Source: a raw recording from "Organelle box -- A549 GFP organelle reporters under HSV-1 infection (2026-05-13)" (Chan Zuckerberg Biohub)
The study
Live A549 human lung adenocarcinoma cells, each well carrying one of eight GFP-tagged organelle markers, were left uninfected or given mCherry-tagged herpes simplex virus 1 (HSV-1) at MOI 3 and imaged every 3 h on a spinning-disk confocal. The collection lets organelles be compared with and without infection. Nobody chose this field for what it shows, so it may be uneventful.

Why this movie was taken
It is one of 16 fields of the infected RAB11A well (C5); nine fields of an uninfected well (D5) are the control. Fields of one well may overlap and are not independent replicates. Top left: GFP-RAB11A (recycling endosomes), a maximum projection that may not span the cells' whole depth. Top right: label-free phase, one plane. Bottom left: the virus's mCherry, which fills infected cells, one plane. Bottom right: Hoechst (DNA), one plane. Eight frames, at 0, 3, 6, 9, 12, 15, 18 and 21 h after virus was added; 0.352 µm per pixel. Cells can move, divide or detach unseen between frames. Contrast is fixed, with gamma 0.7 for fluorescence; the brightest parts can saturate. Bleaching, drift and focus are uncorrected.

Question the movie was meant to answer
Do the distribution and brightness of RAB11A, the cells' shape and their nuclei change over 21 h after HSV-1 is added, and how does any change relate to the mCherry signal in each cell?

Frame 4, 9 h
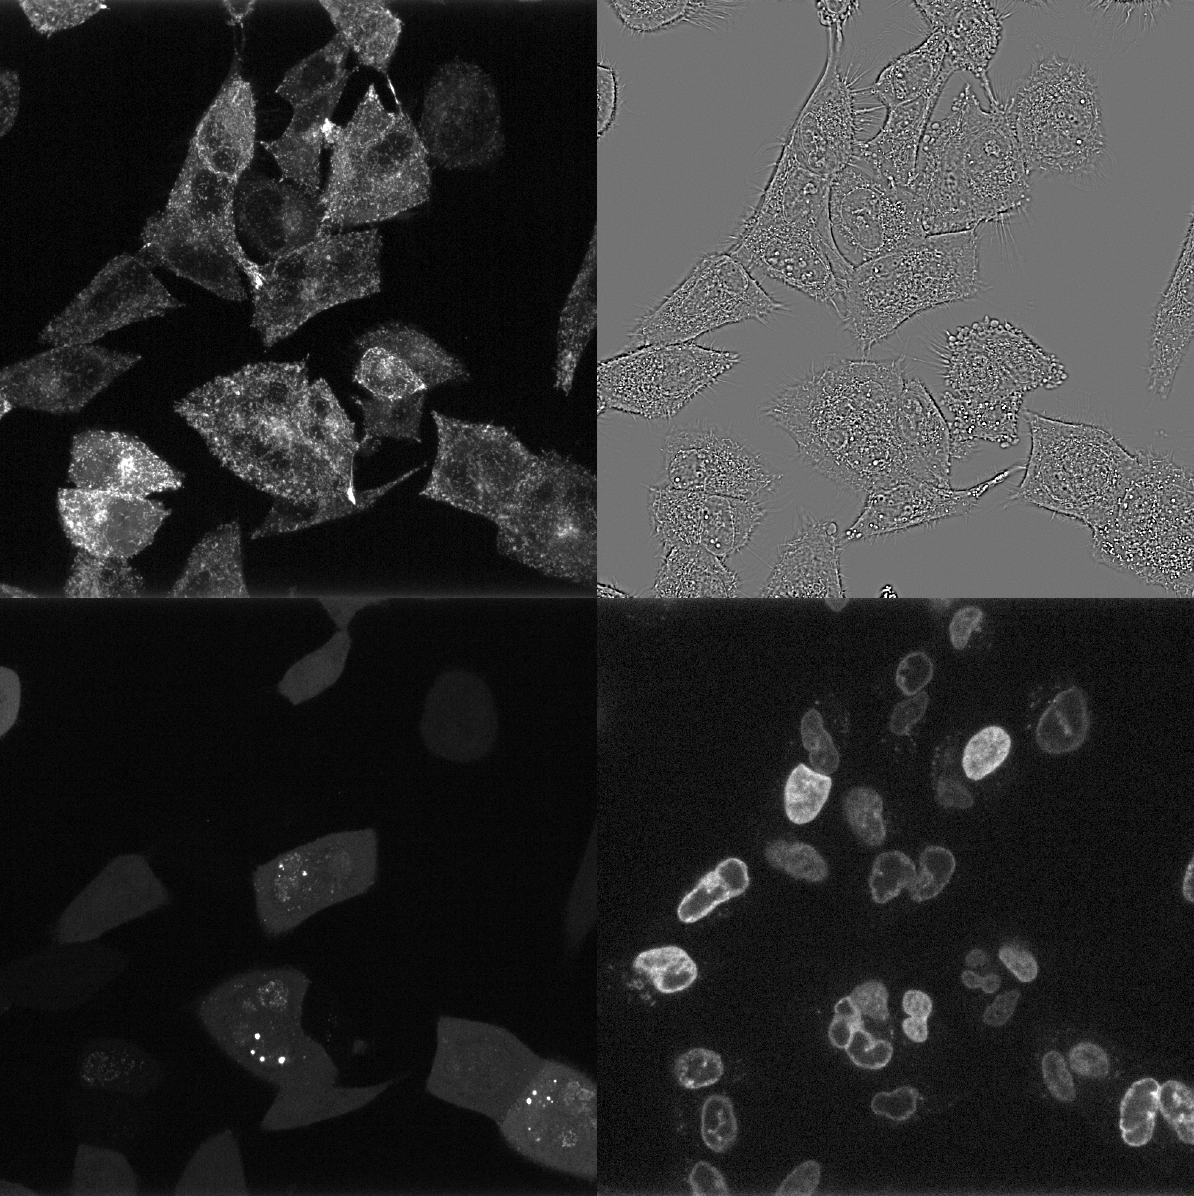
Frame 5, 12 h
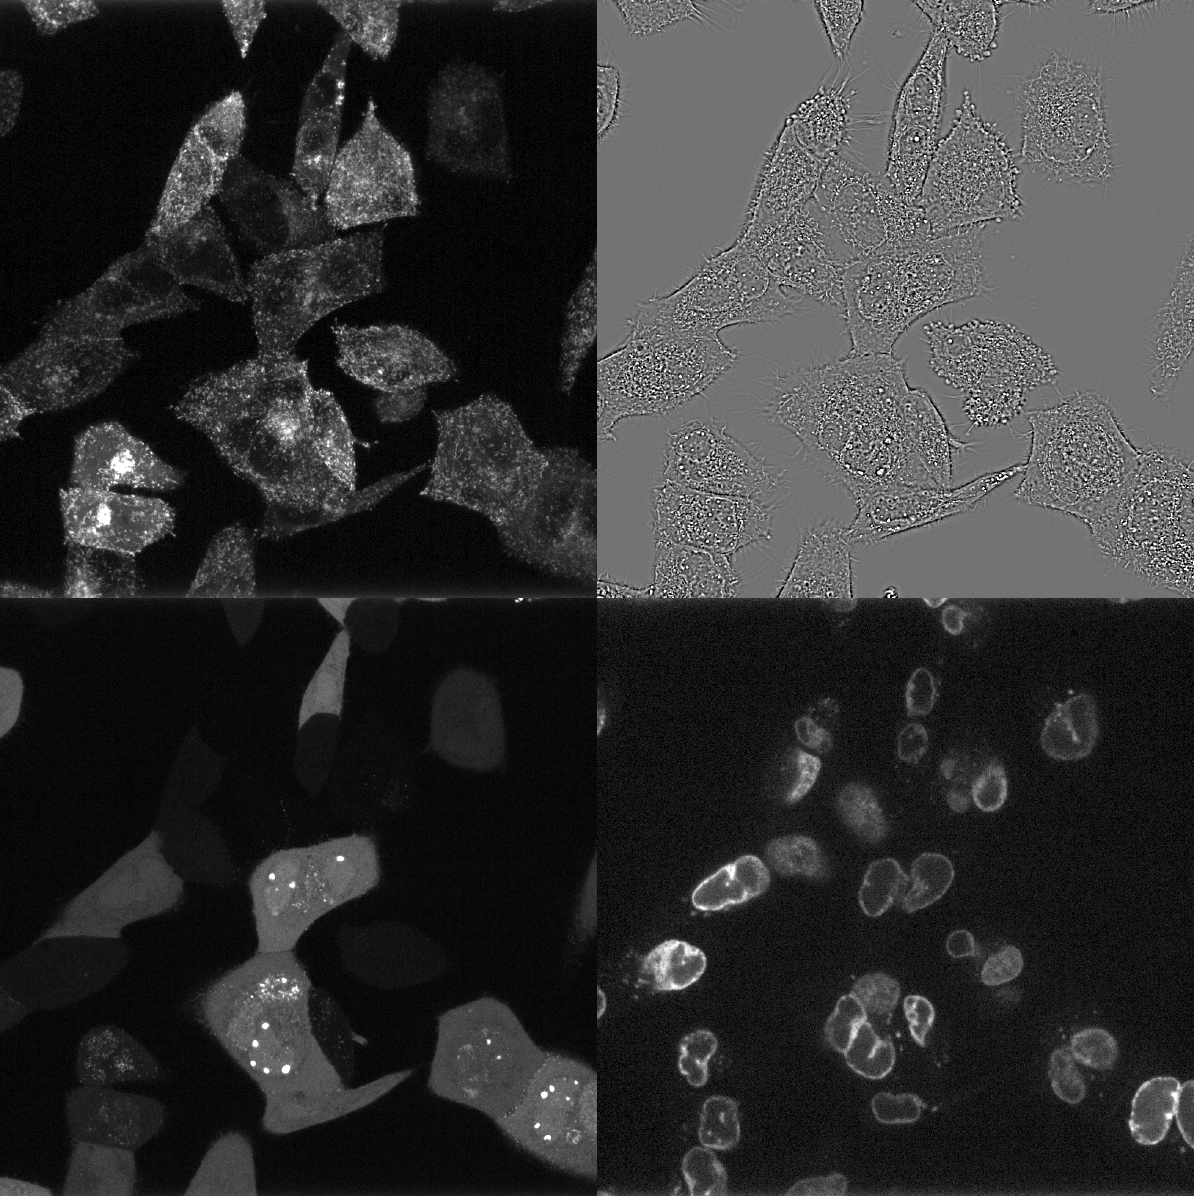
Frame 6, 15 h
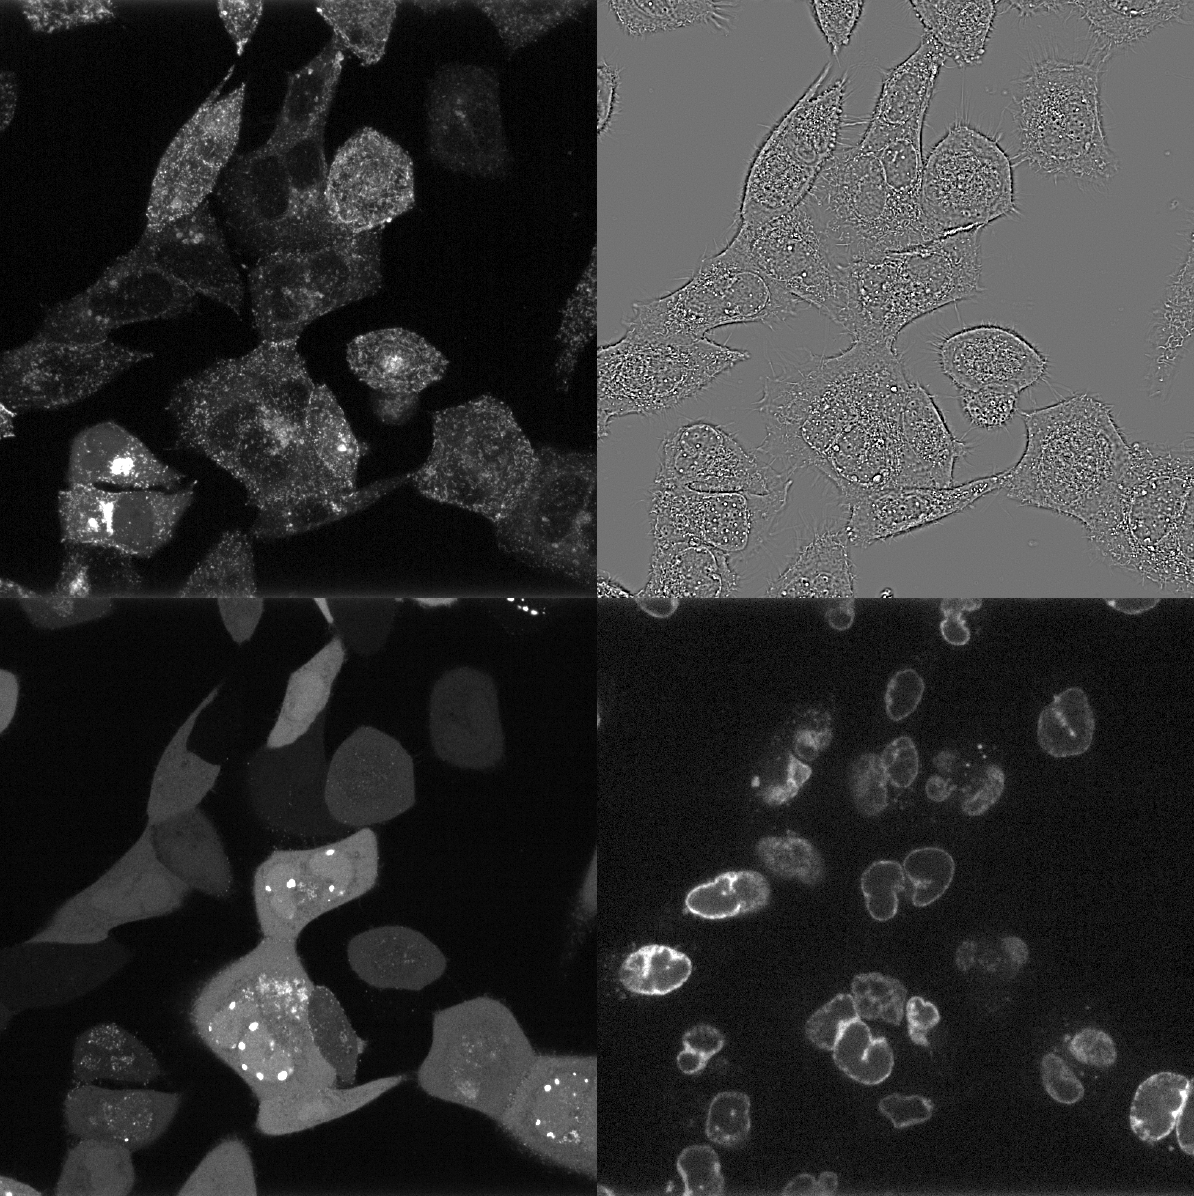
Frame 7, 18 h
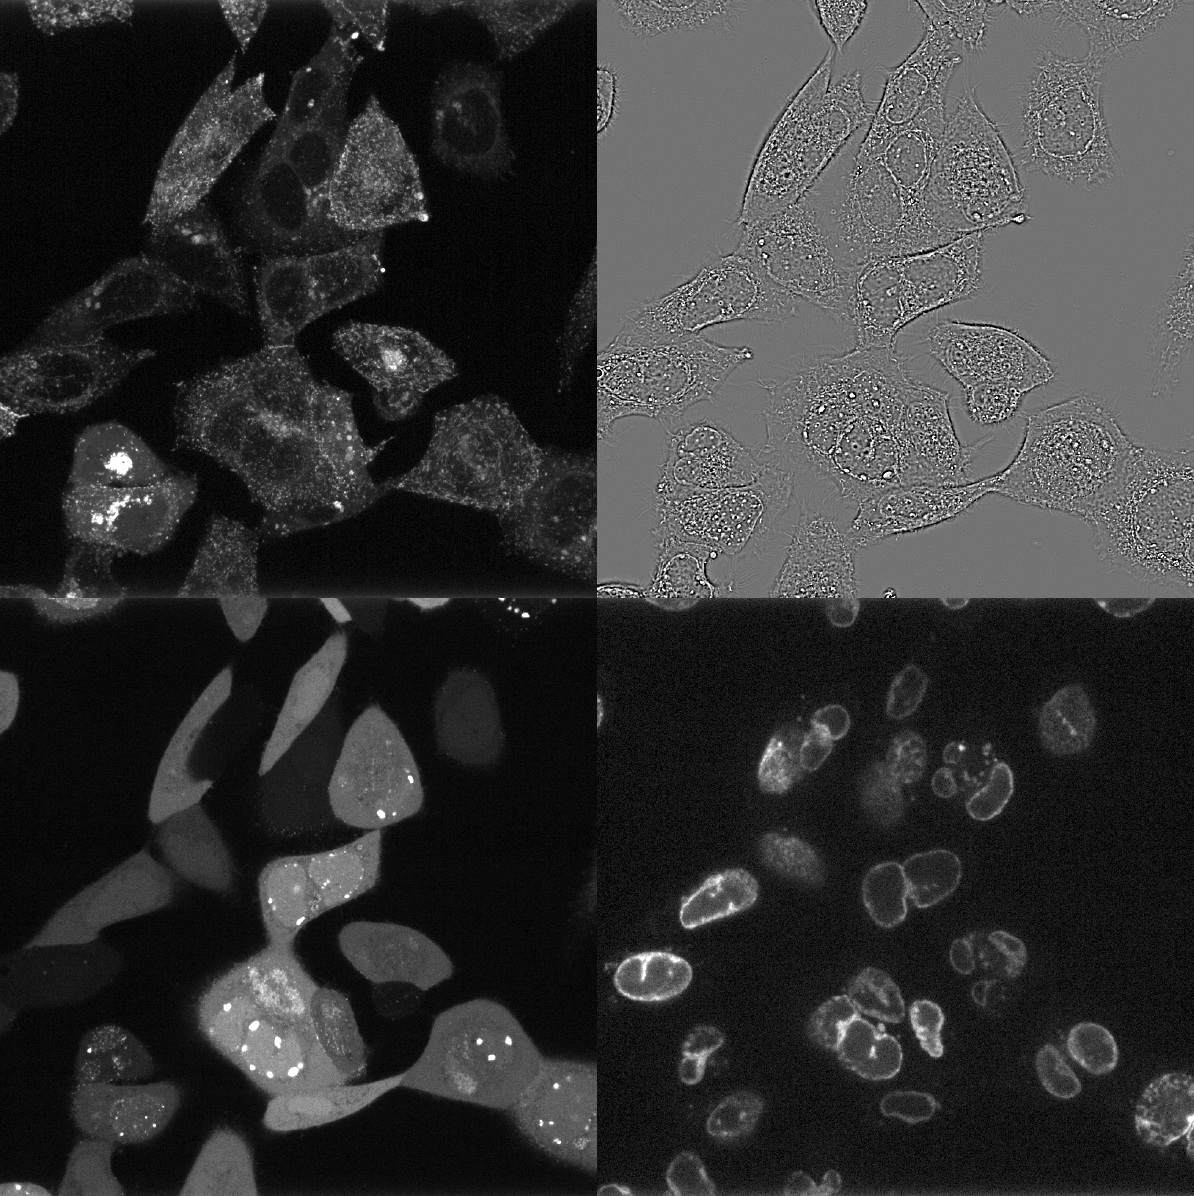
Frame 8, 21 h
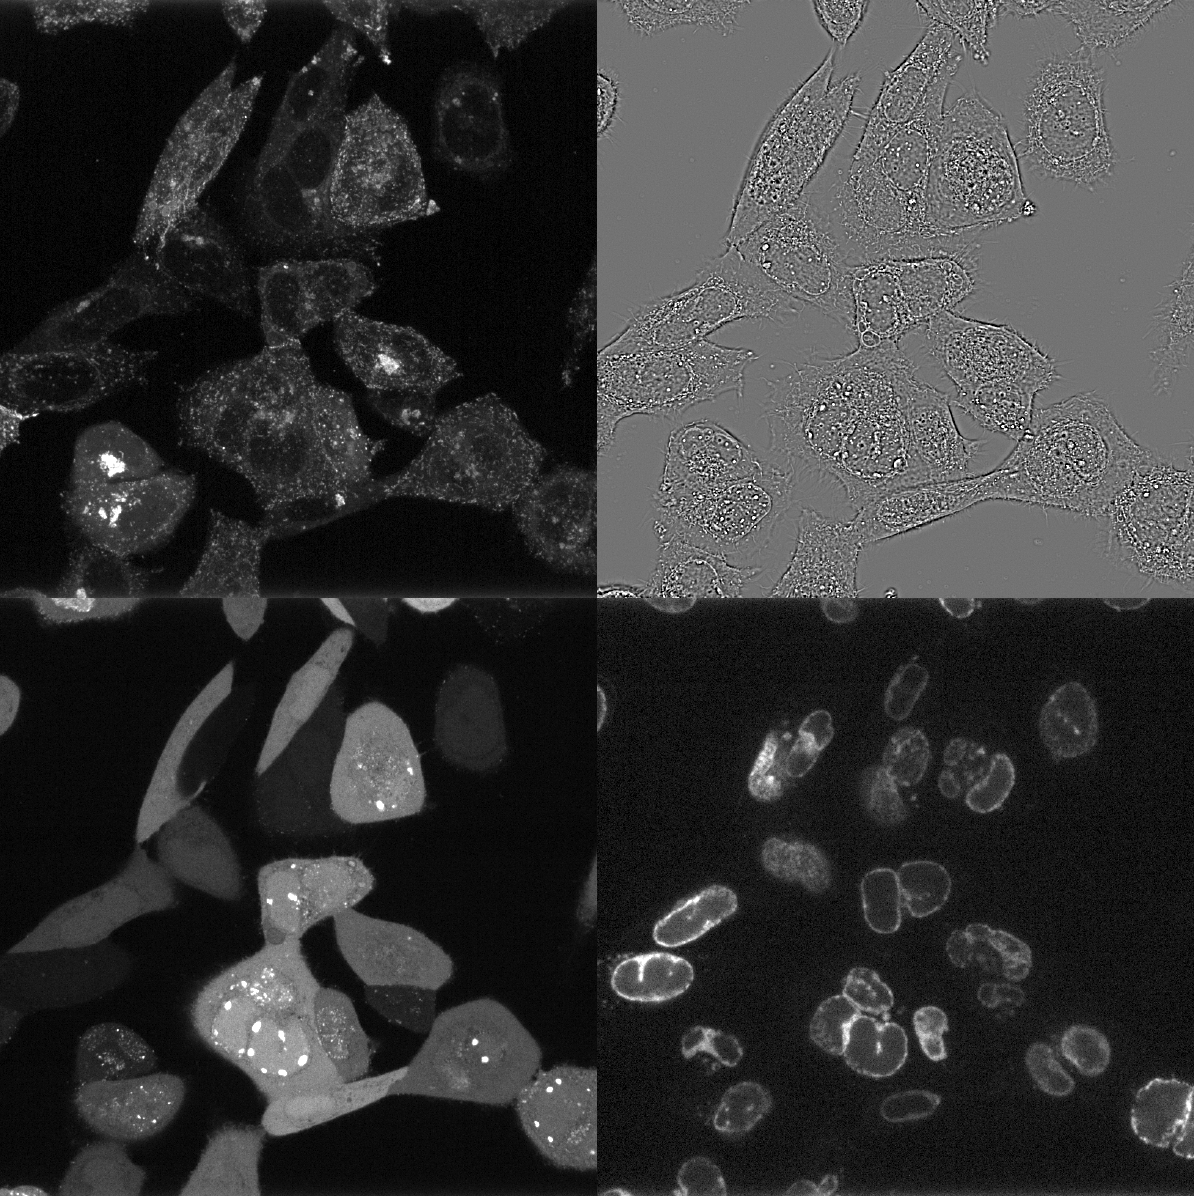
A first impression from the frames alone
Viral mCherry concentrates at a dense RAB11A mass. Seen: the cell's recycling endosomes gather into a compact mass by 12 h. mCherry is enriched there about threefold at 12 h and still about 1.6-fold at 21 h (values from the notes), while diffuse GFP fades. Equally bright RAB11A foci at 0-3 h carried no mCherry, so crosstalk is unlikely. Known: HSV-1 takes its final envelope from cytoplasmic membranes, and Rab11/recycling membranes are implicated. Inference: viral product may be collecting at recycling membrane as an envelopment-like site. It could also be an aggresome or a degradative cluster. The enrichment is clear in only one cell.

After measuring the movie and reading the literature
Virus specks sometimes gather at recycling endosomes
In a minority of herpes-infected cells, specks of the red viral signal collect where recycling endosomes have bunched up beside the nucleus, while in other infected cells a similar bunch shows no extra red or less red than its surroundings.

What is untested comes first. There is no red z-stack, no second viral or lysosomal marker and no EM, and the mCherry fusion is not named. Nothing here shows envelopment or shared membrane.

What is seen is sound. In the upper cell of the lower-left pair, recycling endosomes draw into one compact mass beside a nucleus that becomes ring-stained and indented. Viral mCherry appears as puncta in the nucleus and at that mass. The mass carries 2.1 times the cytosol's mCherry at 9 h, 3.1 at 12 h and 1.8 to 2.8 later, above every shifted mask position in the cell. The late value depends on the mask.

It is not unique, but it is uncommon. The lower cell is enriched 1.4- to 1.5-fold. With weaker cells in this field, C_5_2 and C_5_12 (1.2- to 1.3-fold at 15 h), five infected cells show it. An unseeded search at 12 h found 34 RAB11A concentrations in four infected fields; only two held puncta inside a mass. C_5_6 gave no clear case. All infected fields are one well.

The internal control is useful but small. In three cells with smooth mCherry and a compact RAB11A mass, red at the mass is 0.68 to 0.96 of cytosol. Bleed-through or thicker cytoplasm would have raised it, and bright foci at 0-6 h and in uninfected cells are dark in red. But other RAB11A masses stay unenriched although their cells have bright mCherry puncta, some beside the mass, and nuclear granularity does not predict enrichment. No rule that puncta go to RAB11A is supported. Over all detected cytoplasmic puncta GFP is not raised, with a noisy detector. In C_5_2 enrichment fades by 21 h.

Could processing have made it? GFP is a maximum projection, often saturated, and mCherry is one plane, so puncta above or below the mass could look inside it. The red puncta themselves are single-plane and not a projection effect. Frames were not averaged.

The likeliest account is the known juxtanuclear assembly region. The nearest paper opened, PMC7948757, shows viral gC with gathered early endosomes and lysosomes there, then dispersal; PMC12716837 adds capsids; PMC12346171 reports Rab11 accumulation with partial gD overlap; PMC8262985 states that Rab11 is needed for envelopment. A degradative or aggresome-like cluster remains a serious rival: Hoechst at masses, also where red is excluded and in uninfected cells, points to other crowded organelles. What is left as new is a live view in a few cells.

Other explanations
(a) Aggresome or degradative cluster of viral protein at the microtubule-organising centre, RAB11A only a neighbour: about 35%, not excluded. For: faint Hoechst lies at the mass (0.034 vs 0.009 cytosol), but also at a C_5_6 mass that excludes mCherry (0.063 vs 0.017) and at an uninfected one (0.033 vs 0.011), so such places are crowded with other organelles; which ones is unknown. mCherry clusters can also form with no RAB11A mass.
(b) Projection coincidence (red one plane, GFP projected): about 13% as the whole account. Puncta fitting the outline at several times argue against it; it cannot be ruled out.
(c) GFP bleed-through: about 1%. No red at bright foci at 0-6 h, in uninfected cells or in smooth-mCherry cells' masses.
(d) Thicker cytoplasm or autofluorescence: about 1%. Smooth mCherry is lower, not higher, at masses; uninfected cells are dark in red.

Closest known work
Nearest: PMC7948757 (opened, passages read): gC-mCherry/eYFP-ICP0 HSV-1 in fibroblasts; gC first appears juxtanuclear, early endosomes (Rab4a) and lysosomes gather there, and endosomes later disperse. Same: juxtanuclear viral product with gathered endocytic membrane, then dispersal. Differs: no RAB11A in the passages read.
PMC12716837 (opened, passages): eYFP-VP26 capsids and gM-mCherry membranes interspersed at juxtanuclear assembly compartments; cryo, no RAB11A in passages read.
PMC12346171 (opened, passages): Rab5 and Rab11 accumulate in HSV-1-infected RPE-1 cells; gD overlaps Rab11 only partly unless drug-treated; fixed cells.
PMC8262985 (opened, passages): HSV-1 uses recycling endocytic membranes for its envelope; Rab11 among four Rabs needed.
PMC4810254 (opened, passages): review citing Hollinshead 2012 EMBO J (not opened) on Rab5/Rab11-regulated tubules in envelopment.
PMC3432071 (opened, passages): fluorescent VP26 can aggregate in nuclei.
PMC7503644 (opened, passages): PRV particles travel in Rab11A-bearing vesicles.
Left as new: only live time-points of mCherry puncta at a GFP-RAB11A mass in a few A549 cells.

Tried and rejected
Automatic detection in five movies: per-frame median ratios mostly 1.0-1.3, with rings crossing into neighbours giving values up to 19; not used for claims. First seeded test failed through a mask bug; not used. Seeded cells were chosen by eye, and calling cells punctate or diffuse by their cytoplasm is partly circular; classifying by nuclear granularity instead did not separate enriched from non-enriched cells. Unseeded census at 12 h gave 2 real cases in 34 detections; the 15 h list was cut off in printing and 18 h was not shown, so no denominator is given there. Five high 15 h ratios in the census (main y208,x336 2.75; main y214,x152 1.30; C_5_2 y271,x520 1.66; C_5_12 y488,x508 1.94 and y258,x448 1.15) are edges, neighbours or noise on inspection. C_5_12's very bright GFP cell gave up to 6.15 from overlapping cells, not puncta. C_5_2 y135,x206 is equivocal: 1.24 (null 0.24) at 9 h with puncta on the rim, 1.42 at 12 h, 0.93 at 15 h. Two diffuse examples were dropped from the control count: C_5_2 y348,x220 is a round vacuole-like body (0.65-0.85), and C_5_2 y146,x92 had only 14 null positions (0.94). Reading Hoechst at the mass as viral DNA was rejected.

